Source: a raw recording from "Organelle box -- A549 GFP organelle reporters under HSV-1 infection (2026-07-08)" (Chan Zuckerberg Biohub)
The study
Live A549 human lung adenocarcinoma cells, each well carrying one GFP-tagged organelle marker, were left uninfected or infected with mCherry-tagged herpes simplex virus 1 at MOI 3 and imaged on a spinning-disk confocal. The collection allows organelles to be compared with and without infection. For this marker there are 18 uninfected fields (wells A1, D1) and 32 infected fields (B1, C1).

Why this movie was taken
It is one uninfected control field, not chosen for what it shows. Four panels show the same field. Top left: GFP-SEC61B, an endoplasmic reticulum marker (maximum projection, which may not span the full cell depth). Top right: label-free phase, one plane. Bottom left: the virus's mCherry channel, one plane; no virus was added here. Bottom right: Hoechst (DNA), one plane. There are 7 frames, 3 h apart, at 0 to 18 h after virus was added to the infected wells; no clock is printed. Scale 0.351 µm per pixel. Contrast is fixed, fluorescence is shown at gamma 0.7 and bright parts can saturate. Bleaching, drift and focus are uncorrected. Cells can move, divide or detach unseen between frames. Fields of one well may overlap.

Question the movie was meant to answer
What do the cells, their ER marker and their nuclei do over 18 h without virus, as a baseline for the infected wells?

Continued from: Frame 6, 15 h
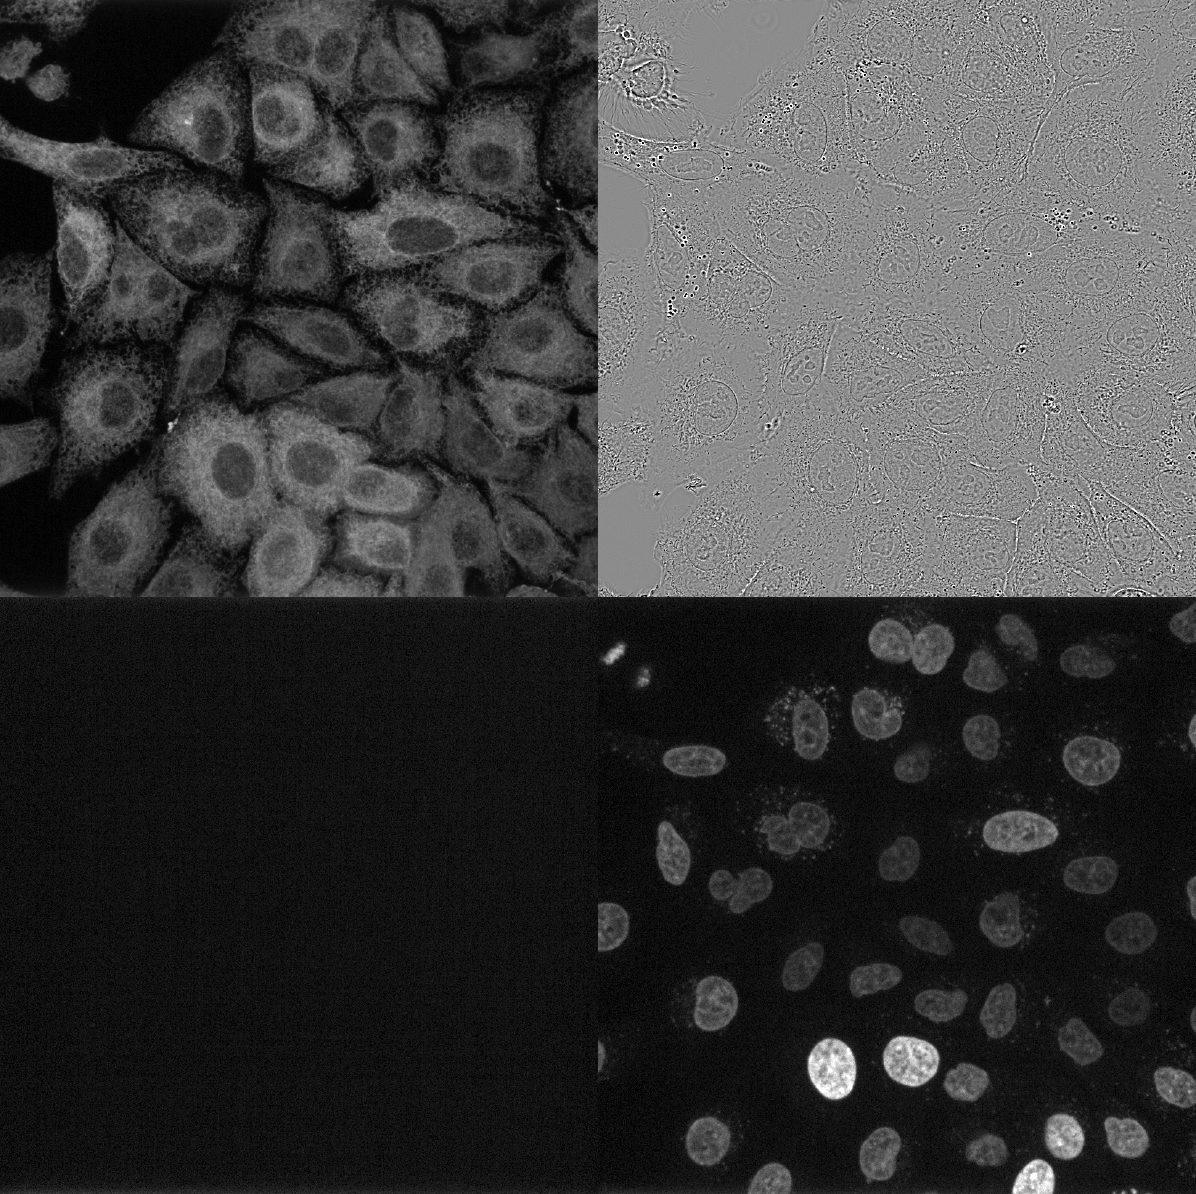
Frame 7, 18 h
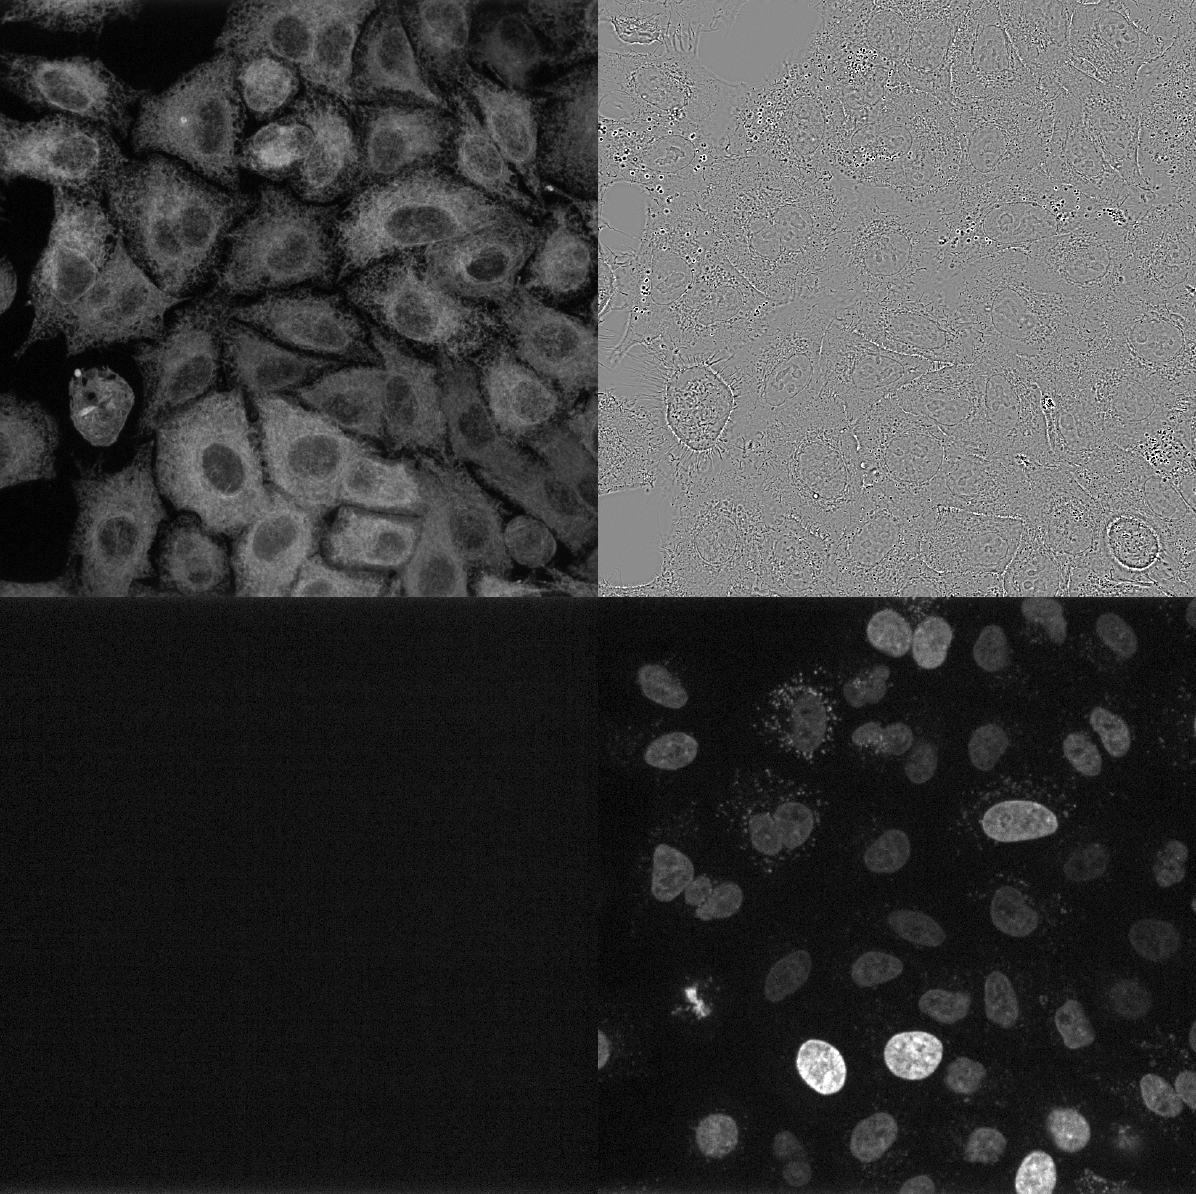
Division continues to the end, and some cells still show faulty chromosome organisation. Beside the gap, a cell that was flat with one indented nucleus has rounded up on retraction fibres. Its chromosomes form an irregular bar about 11 µm long and 3 µm thick, perhaps a metaphase plate seen edge-on but not yet aligned; prometaphase or a multipolar spindle is also possible, and early death is less likely. Fainter outlying specks may be unaligned chromosomes, but Hoechst puncta already lay beside this nucleus at 15 h. Its SEC61B has lost the nuclear rim and forms a bright streak near the chromatin. A second cell, in the lower sheet, has also rounded, without a clear rim, but its chromatin is blurred, so its stage is uncertain.

One telophase daughter at the edge has probably flattened, with a decondensed oval nucleus, SEC61B rim and peripheral network; the other has probably left the field. In the upper sheet, a large round-nucleus cell has probably become two neighbours. The lobed-nucleus cell nearby has given way to compact cells with small nuclear bodies, suggesting uneven segregation. In the lower sheet, one large nucleus has been replaced by two small, dim, SEC61B-rimmed nuclei in a compact ER mass, probably another recent division, although cytokinesis cannot be judged.

mCherry remains absent: the uninfected baseline includes migration, ER remodelling, rounding and abnormal nuclei.

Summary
The ER is one continuous membrane that encloses the nucleus and extends outward. SEC61B therefore shows how uninfected A549 cells carry this membrane through movement and division. From 0 to 9 h, cells at the free edge crawled onto open substrate, and their ER travelled with them, including into trailing processes. Division became prominent by 9 h, when four cells had probably each become two. At 12 h a cell was caught in mitosis, with condensed chromosomes and no SEC61B nuclear rim; by 15 h two neighbours with rimmed nuclei stood in its place. The outermost free-edge cell was probably in telophase at 15 h, and another rounded cell had clumped chromosomes at 18 h. Daughters re-spread a lacy ER, regrew their nuclei and helped to close gaps: cells covered about 55% of the field at 0 h and 86% at 18 h. Visible nuclear bodies rose from roughly 35 to about 50, although migration and lobed nuclei also affect this count. Lobed and multiple nuclei were present throughout.

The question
Without virus, the cells stay attached, migrate and keep dividing, with no obvious wave of death. Interphase ER remains perinuclear and lacy at every time point (0 to 18 h). The clearest SEC61B rim loss accompanies mitosis (12 and 18 h), with rims rebuilt by 15 h after the first. Most nuclei are smooth ovals, but misshapen nuclei begin at 0 h. SEC61B signal per cell area fell by about a sixth by 9 h, then held; bleaching or cell spreading could explain it. The mCherry channel stays empty. Two other uninfected fields, one from another well, also filled in (70 to 96% and 44 to 88% cover). One infected field instead opened up (65 to 37%) as cells shrank or rounded and mCherry rose from 6 h.

The movie answers the question clearly for general behaviour, but only partly for division outcomes and fine ER structure: 3 h gaps hide most mitoses, projection blurs dense ER, and bleaching is uncorrected. These few fields cannot give baseline frequencies or a full infected comparison.

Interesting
1. The central binucleate cell was probably replaced by three cells between 3 and 6 h, whereas the upper binucleate cell kept paired nuclei to 18 h. Extra centrosomes may have produced a multipolar division; after genome doubling, cells may divide multipolarly or cluster centrosomes into a nearly bipolar spindle (PMC11287020). Confidence is moderate; imaging every 5 minutes with centrosome and chromosome markers would test this.

2. Hoechst puncta surround several nuclei from 0 h and became more numerous, especially in one upper cell from 9 to 18 h. That cell also has a compact SEC61B spot at 15 and 18 h. Two other uninfected fields carry similar puncta without a steady rise, so they belong to the baseline. They could be dye in lysosomes, mitochondrial DNA or cytosolic DNA. Their presence is clear but their identity is not, and a link to the SEC61B spot is a guess. Lysosomal, mitochondrial and DNA-specific co-labelling, with dye-free controls, would separate these.

3. Two neighbours with intense Hoechst apparently never divided over 18 h. They may have high DNA content, slow cycling or weak dye efflux. Persistence is well supported, but the cause is unknown; a FUCCI reporter, DNA quantification and ABCG2 inhibition would test it.

